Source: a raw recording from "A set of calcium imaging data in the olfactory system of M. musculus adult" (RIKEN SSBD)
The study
The authors use in vivo two-photon GCaMP imaging at several levels of the adult mouse olfactory system (sensory neuron cell bodies, their axon terminals in glomeruli, mitral/tufted cells) to compare activity during nasal airflow and during odors at several dilutions.

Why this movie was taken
It is one of many odor trials, not chosen for what it shows. The mouse is tracheotomized, with artificial sniffing, one cycle per 0.6 s (inferred). GCaMP3 (brighter when calcium rises) reports mitral/tufted cells, probably dendrites in glomeruli (inferred). Odor: valeraldehyde 1:100 (inferred from file label) for 12 s; onset is not recorded, inferred at about 55 s. Both panels show the same 274 x 24 µm strip, 0.66 µm per pixel. Top: fluorescence. Bottom: dF/F against the 48-53 s mean, blurred 4 µm: black no change, red +30%, yellow +80%, white +150% or more, blue -25%, cyan -50%. Frames are 0.095 s apart, each averaging 3 scans, covering 48.0-75.9 s of an 81 s recording. Detector offset is not subtracted; motion and bleaching are not corrected.

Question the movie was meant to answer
Does mitral/tufted calcium signal change around the odor exposure and, if so, where, when and in which direction?

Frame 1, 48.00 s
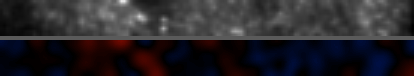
Mitral and tufted cells are the output neurons of the olfactory bulb. Each usually sends one primary dendrite into a single glomerulus, where its tuft receives glutamate from sensory axons that share one odorant receptor. Periglomerular and short-axon cells can inhibit both the axon terminals and the tufts, so an odor may raise calcium in one glomerulus and lower it in its neighbor. Mouse glomeruli are typically 50-100 µm wide, so this strip probably crosses a few of them. GCaMP3 gives a diffuse, mottled signal, as expected of tangled dendrites, with darker gaps that could be glomerular borders or vessels and a few bright spots that may be dendrites seen end-on.

The tissue is at baseline, with odor expected about seven seconds from now. Artificial sniffing continues, and airflow alone can excite sensory neurons mechanically, so this is a ventilated baseline rather than true rest. Calcium sits close to its mean: patches around the brighter neuropil are modestly above it, while much of the dimmer neuropil on the other side is slightly below. These small deviations could be sniff-linked or spontaneous activity, but photon noise or slight tissue motion would look the same in one frame. Valeraldehyde will test which tufts are driven and which are suppressed.

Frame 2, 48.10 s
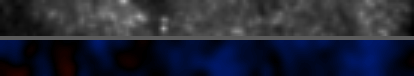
The mitral and tufted tufts remain at their ventilated baseline, and the small calcium differences noted a moment ago have not held. Most of the positive patches in the brighter neuropil have faded, and nearly the whole strip now sits slightly below its mean, including dim neuropil that was near zero. The earlier patches are therefore better read as a passing state than as a lasting difference between glomeruli.

A shallow dip shared this widely is not what one glomerulus being inhibited would produce, and photon noise, which is independent from place to place, would not lower most regions together. It could be the falling phase of a sniff-linked calcium rhythm, since one 0.6 s cycle spans about six frames and airflow can drive many glomeruli together. Calcium leaves GCaMP3 with a half-time of roughly 0.13 s at body temperature [PMC4630588], so a fall of a few percent within 0.1 s is possible; a slight focus shift would look similar. Recurrence every six or so frames would favor sniffing. Odor is not expected for about seven seconds, so this is not valeraldehyde suppression.

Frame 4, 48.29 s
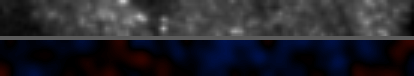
The mitral and tufted tufts are still at their ventilated baseline. The shared dip deepened for one more frame, to 48.19 s, then largely reversed by 48.29 s. Most of the strip is back near its mean, with faint positive patches in the brighter neuropil and at the opposite end, while the neuropil between them stays slightly low.

A fall and rebound of 5 to 10% within about 0.3 s across several probable glomeruli is quick, but within reach of calcium: GCaMP3 releases calcium with a half-time near 0.13 s at body temperature and brightens faster still [PMC4630588]. A brief pause in airflow-driven input to many glomeruli could therefore produce it. At the lowest point, a bright spot at the edge of the brighter neuropil, possibly a dendrite, faded and then recovered in the same place. The neuropil around it faded and recovered with it, less strongly, so a calcium swing in that dendrite and a brief focus shift both fit. Structures moved sideways by less than about 0.3 µm, which leaves only focus as a movement explanation. Less than one 0.6 s cycle has been seen.

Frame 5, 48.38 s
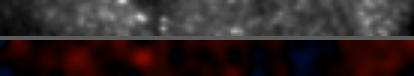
The mitral and tufted tufts remain in pre-odor baseline, but the rebound has now carried past the mean. Modest gains of about 5 to 8% have spread through the brighter neuropil and the opposite end, with less in the tissue between, and they are strongest (near +30%) at the bright, possibly dendritic spot. One patch of the intermediate neuropil stays slightly low.

A rise this quick is what GCaMP3 would show if airflow-driven sensory axons excited several glomeruli together, with the low patch belonging to one that is less driven. Tissue returning to focus would also brighten many structures at once, most strongly at a small bright spot, so one rise does not settle the cause. The positive patches at 48.00 s came only about 0.4 s before these, but they were already fading then. They may have been the tail of the previous crest and so do not conflict with a 0.6 s sniff. Valeraldehyde is still not expected.

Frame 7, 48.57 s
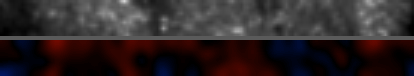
The mitral and tufted tufts are still at their ventilated baseline. The shared rise spread further for one more frame, to 48.48 s, covering nearly all the brighter neuropil and its neighbor across the dark gap, then became patchy again by 48.57 s. Part of the intermediate neuropil stayed slightly low throughout, so the rise was not uniform along the strip. That could mean a less-driven glomerulus, or tissue that shifts focus differently.

The possible dendrite at the edge of the brighter neuropil is a poor test between these. It fell from about +30% to slightly below its mean in 0.19 s, faster than the neuropil around it. Such a fall is near the limit of GCaMP3's own decay, but the spot is small and its signal noisy, and a dendrite can carry larger calcium swings than its surroundings, so movement need not be the cause. The strip has now dipped and risen once within about one 0.6 s sniff. That is compatible with airflow-driven input but does not yet establish a rhythm.

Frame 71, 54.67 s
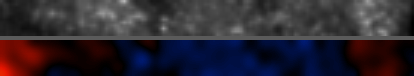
Artificial sniffing has been pacing the mitral and tufted tufts all through the baseline. Since 48.48 s the brighter neuropil, the opposite end and most of the intermediate neuropil have crested together about every 0.6 s, typically 3 to 15% above their mean, through some ten cycles. Such regular, shared pulses fit sensory axons responding to airflow itself, as roughly half of glomeruli do in other work [PMC13116878]. Sideways movement locked to the sniff is only about 0.1 µm; a small focus contribution is not excluded. One glomerulus-sized part of the intermediate neuropil, next to the opposite end, hardly follows, so it is probably only weakly airflow-driven.

The rise at the opposite end near 54.48 s falls on the expected sniff beat and is no larger than earlier baseline crests, so it is not yet an odor response. In the current frame, however, the dim tissue beyond the brighter neuropil rises by about +20%, up to +35% at its edge, off that beat, while the brighter neuropil fades. This tissue had shown almost no sniff rhythm. Its absolute gain is already like the opposite end's, so it is not just an artifact of a low baseline. Because odor timing is only inferred, persistence over the next frames will be the test.

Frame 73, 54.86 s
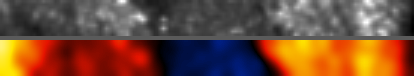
Valeraldehyde has probably reached the nose: calcium is now rising steeply in some mitral and tufted tufts and not in others. The dim tissue beyond the brighter neuropil, already rising at 54.67 s, climbs through two more frames to about +100%, so that jump now looks like the leading edge of the response rather than noise. The opposite end and the neuropil beside it follow 0.1 s later and reach roughly +60 to +80%. The brighter neuropil joins last and more weakly, at about +20 to +30%. Sensory axons carrying different receptors probably recruit their glomeruli with different strength and delay.

The remaining middle, about 70 µm wide, stays slightly low, with a sharp border against its active neighbor. What I called one intermediate neuropil is therefore probably at least two glomeruli. Spots beside the dark gap hold their position, so movement cannot easily explain these gains. The middle's shallow dip is no deeper than baseline dips, so inhibition is not yet shown.

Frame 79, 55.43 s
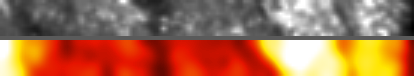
Valeraldehyde's effect now spans nearly the whole strip, but the mitral and tufted tufts follow different time courses. The low middle was a late responder rather than a suppressed one: it reaches its mean at 54.95 s, climbs to about +40% by 55.24 s, then eases back. Because it rises while the opposite end falls, stray light from that end cannot explain it. Weaker sensory input or early local inhibition could have delayed it.

The opposite end peaks near 55.0 s, sags to about +45%, then rebounds to about +75% by 55.43 s, roughly one 0.6 s sniff after its first rise. That suggests a second odor-laden sniff, though one more cycle is needed. Its neighbor and the dim tissue at the far side hold near or above +120%, so their drive probably outlasts each sniff. The brighter neuropil peaks near +50% and declines. Sags this fast, with structures in place, show that calcium and GCaMP3 here can fall substantially within 0.2 s.

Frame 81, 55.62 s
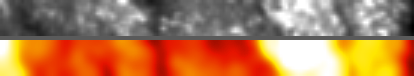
A second wave of excitation is reaching the weaker mitral and tufted tufts, in much the same order as the first. After the opposite end rebounded by 55.43 s, the brighter neuropil climbs from roughly +30% to +45%, and the late-responding middle from about +25% to nearly +40%. Most of both gains come in the last 0.1 s. The opposite end, meanwhile, holds near +80%. This repeated delay strengthens the case for a second odor-laden sniff, with weakly driven tufts probably needing longer for sensory input to build up. If so, the middle should crest near 55.8 s, one sniff after its 55.24 s peak.

The neighbor's region above +150% widens slightly within the same border, and the dim far tissue stays high. Their calcium probably has too little time to clear between sniffs. Bright spots keep their positions, arguing against sideways movement, although a small focus change could add to the shared rise, which also faintly includes the dark gap.

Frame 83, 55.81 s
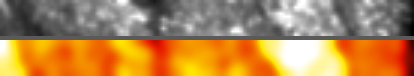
The glomeruli are now in opposite phases of the same odor-driven rhythm. Mitral and tufted tufts at the opposite end lose calcium, falling from about +75% to +50% over two frames, while the late-responding middle climbs from about +35% to nearly +60% and the brighter neuropil from about +45% to nearly +60%. The opposite end's fall comes about one 0.6 s sniff after its first sag, which strengthens the case for sniff-locked drive. Its early receptor input may simply end sooner, or periglomerular inhibition may cut it short; the movie cannot separate these.

The middle and the brighter neuropil have passed their first-sniff peaks, so calcium is probably summing across sniffs, although a stronger second input would look the same. The middle has not visibly turned down, so its predicted crest is not confirmed. The neighbor eases slightly but stays strongly active, and the dim far tissue holds. Opposite changes among structures that keep their positions make a shared focus shift, which I allowed earlier, less likely.

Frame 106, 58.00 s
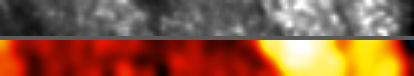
Valeraldehyde still drives the mitral and tufted tufts at every sniff, but the response is becoming more selective. Over the latest cycle, the late-responding middle and the brighter neuropil swing between about +20% and +35 to +45%, so even their crests fall short of the nearly +60% seen at 55.81 s. The dim far tissue has dropped further, from above +110% to about +40%, losing most of its response within two seconds. The neighbor, in contrast, swings between about +90 and +120%, with crests down only modestly from the second sniff's +140%, and the opposite end still crests near +75%.

The summation I suggested earlier therefore did not continue in the weaker tufts. Receptor adaptation or inhibition of sensory axon terminals by local interneurons could explain this decline; weakening odor delivery alone fits less well, unless the strongest tufts are saturated. Nothing has settled below baseline, so suppression remains undemonstrated. Timing is preserved: the middle crests near 57.65 s as the opposite end falls, and the opposite end recovers by 58.00 s as the middle fades, supporting glomerulus-specific sniff phases.

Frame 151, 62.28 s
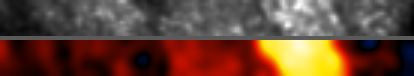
Valeraldehyde excitation has now narrowed largely to one glomerulus. The mitral and tufted tufts at the opposite end, cresting near +75% at 58.00 s, have lost their response by steps: each sniff's crest is lower than the last, about +50% at 59.14 s and +20% at 60.95 s, and the latest swing is only about -7 to +9%. That is within its ordinary baseline swing, so it shows lost excitation rather than inhibition below baseline. The neighbor still cycles between about +65 and +105%, so the odor is probably still arriving. Because the same bright structures remain in place at the opposite end, tissue movement is a poor explanation.

The decline is therefore not confined to weakly driven tufts, as I implied earlier. Receptor adaptation or periglomerular and short-axon inhibition could each end this response. It is not a fixed property of this glomerulus: in three other trials of the same field, the opposite end weakens but keeps cresting at about +35 to +55% until the odor ends. The middle and the brighter neuropil now swing from near baseline to about +20 to +25%, and the dim far tissue has also weakened further. The middle now begins rising before the brighter neuropil, reversing their first-sniff order, so relative timing is shifting too.

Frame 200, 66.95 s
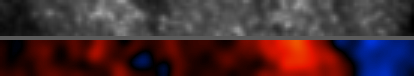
Valeraldehyde drive is probably ending. The last active glomerulus, the neighbor, has weakened gradually, its crests sliding from about +100 to +84% by 66.47 s, but its mitral and tufted tufts then lose calcium in every frame, reaching about +27%, well below the roughly +50% trough of the preceding sniff. This collapse begins about 12 s after the first response, matching the inferred odor duration, although the offset itself is not recorded.

The opposite end keeps a small sniff swing, from about +5 to -12%, until 66.57 s, then sinks to about -14% across nearly its whole width. This is only slightly deeper than its recent troughs and its lowest baseline dip, so it is the first hint of a fall below the airflow-driven level rather than proof. Adapted receptors could respond less to airflow, or inhibition by periglomerular cells could outlast sensory excitation. Less scattered light from the dimming neighbor may contribute.

The middle and the brighter neuropil still make one sniff-paced rise to about +15 to +20%, then fade, while the dim far tissue is close to baseline. Recovery at the opposite end would distinguish a passing trough from sustained suppression.

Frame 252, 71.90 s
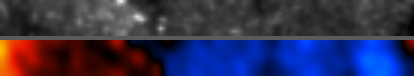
After valeraldehyde, the mitral and tufted tufts have split into two opposite states, separated by a sharp border at the dark gap. The middle, the neighbor and the opposite end all sit below their pre-odor level, by about 15 to 25% on average. At the opposite end and the neighbor the sniff rhythm is gone, although structures remain visible there and move only about 1 µm. The middle keeps a weak rhythm of a few percent, now nearly opposite to the brighter neuropil's: it sinks as that neuropil rises. Adapted receptors may have stopped responding to airflow, and short-axon or periglomerular inhibition, possibly renewed at each sniff in the middle, may persist. In other work, suppressed mitral/tufted calcium nearly always came with reduced glutamate input [PMC8059884].

Across the gap, the brighter neuropil swings from near +8% to about +30% and starts rising again one sniff later, about twice its pre-odor swing. The dim far tissue has rebounded to about +50 to +80%, and it now pulses with the sniff as it did not before odor. Release from inhibition could unmask airflow drive here; lingering odor fits less well, since the neighbor, its strongest responder, is silent. The same split follows odor in three other trials of this field, so it is tied to the odor and is not chance drift or bleaching.

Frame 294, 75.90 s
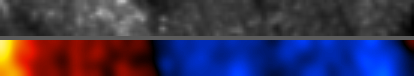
The post-odor split has lasted: about 9 s after the neighbor's collapse, mitral and tufted tufts in the middle, the neighbor and the opposite end remain roughly 10 to 25% below their pre-odor level, with little sniff rhythm. Prolonged receptor adaptation or continuing local inhibition could hold them there. No recovery is visible within this recording. Bleaching is a poor explanation: the fall came within about a second of the collapse and has since stayed nearly flat, and other trials of this field begin again at the earlier relative brightness before repeating the same fall.

Across the gap, the brighter neuropil still pulses once per sniff, from near baseline at 75.42 s to about +30% at 75.71 s and back to +15% by 75.90 s, consistent with airflow-driven input. The possible dendrite at its edge brightens strongly with each pulse. The paired bright spots only about 15 µm away, beside the dark gap, stay nearly steady, so a calcium rise in that dendrite explains this better than focus movement.

The dim far tissue now pulses with the sniff between about +60 and +95%. Its pattern of brightness matches the one it showed at the odor's peak and does not match the neighboring neuropil shifted sideways. The same tufts therefore appear to be active again, and slow drift of brighter neuropil is unlikely; release from inhibition remains one possible cause.

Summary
Mitral and tufted cells receive sensory-axon input in glomeruli, where local interneurons can also inhibit them. Before odor (48.0 to about 54.6 s), calcium in most of the probable tufts pulsed together by about 6% with every 0.6 s artificial sniff, as airflow-driven input would; the neighbor followed weakly and the dim far tissue hardly at all. From 54.67 to 55.05 s excitation spread across the strip, beginning in the dim far tissue, then the neighbor and opposite end, with the brighter neuropil and middle last. By 55.43 s nearly all regions were active, and the shared rhythm had split into waves of different phase.

The response then narrowed. The dim far tissue fell from above +110% to about +40% within three sniffs of 56.2 s and then faded to near baseline, and the opposite end lost its response sniff by sniff until about 62 s, while the neighbor kept cycling with crests sliding from about +140 to +84%. After 66.47 s the neighbor collapsed, probably at odor offset. The strip then split: the middle, neighbor and opposite end stayed about 10 to 25% below baseline to 75.90 s, while the brighter neuropil pulsed with sniffs at about twice its pre-odor swing and the dim far tissue rose again from about 67.3 s.

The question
Yes, for whether, where, when and in which direction; the mechanism stays open. Calcium clearly rises around the expected odor time, and the response is region-specific: 54.86 and 55.43 s show recruitment, and 62.28 s shows the neighbor nearly alone. Borders stay sharp and sideways movement is about 1 µm or less, so movement cannot easily explain this. During odor, regions differ in strength, delay and duration; suppression below the baseline swing is not shown. After about 67 s, signal falls below baseline on one side of the dark gap and rises on the other (71.90, 75.90 s). Three other trials of the same field repeat the recruitment order and the post-odor split, and start from similar relative brightness, so bleaching and chance drift are poor explanations. No blank trial was seen, and odor identity and timing are inferred.

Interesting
1. The dim far tissue responds, fades almost to baseline, then rises again within about a second of the neighbor's collapse, now pulsing with the sniff as it did not before odor. Its brightness pattern matches the odor peak, and all four trials show it. Confidence is high that the off-response is real, low for its cause, such as release from inhibition. Off-responses also occur in some mitral/tufted glomeruli in other work [PMC8474650]. Test with a blank, varied odor durations and GABA receptor blockers.

2. Excitation ends early at the opposite end but persists in the neighbor. This early loss is specific to this trial: in three others the opposite end still crests at about +35 to +55% late in the odor. Receptor adaptation or presynaptic inhibition could explain it, but either must vary from trial to trial. Image sensory-axon calcium and tuft calcium together over repeated trials, with GABA-B blocked.

3. Three regions remain below baseline for about 9 s after the odor; two lose the sniff rhythm, and the middle keeps a weak one nearly opposite to the brighter neuropil's. Adapted receptors may no longer respond to airflow. After 30 s of odor, reduced glomerular responses were traced to the periphery [PMC4585128]; the reversed rhythm may instead point to sniff-timed inhibition. Confidence is high for the drop, low for the mechanism. Record until recovery, pause the airflow, and image the sensory axons.

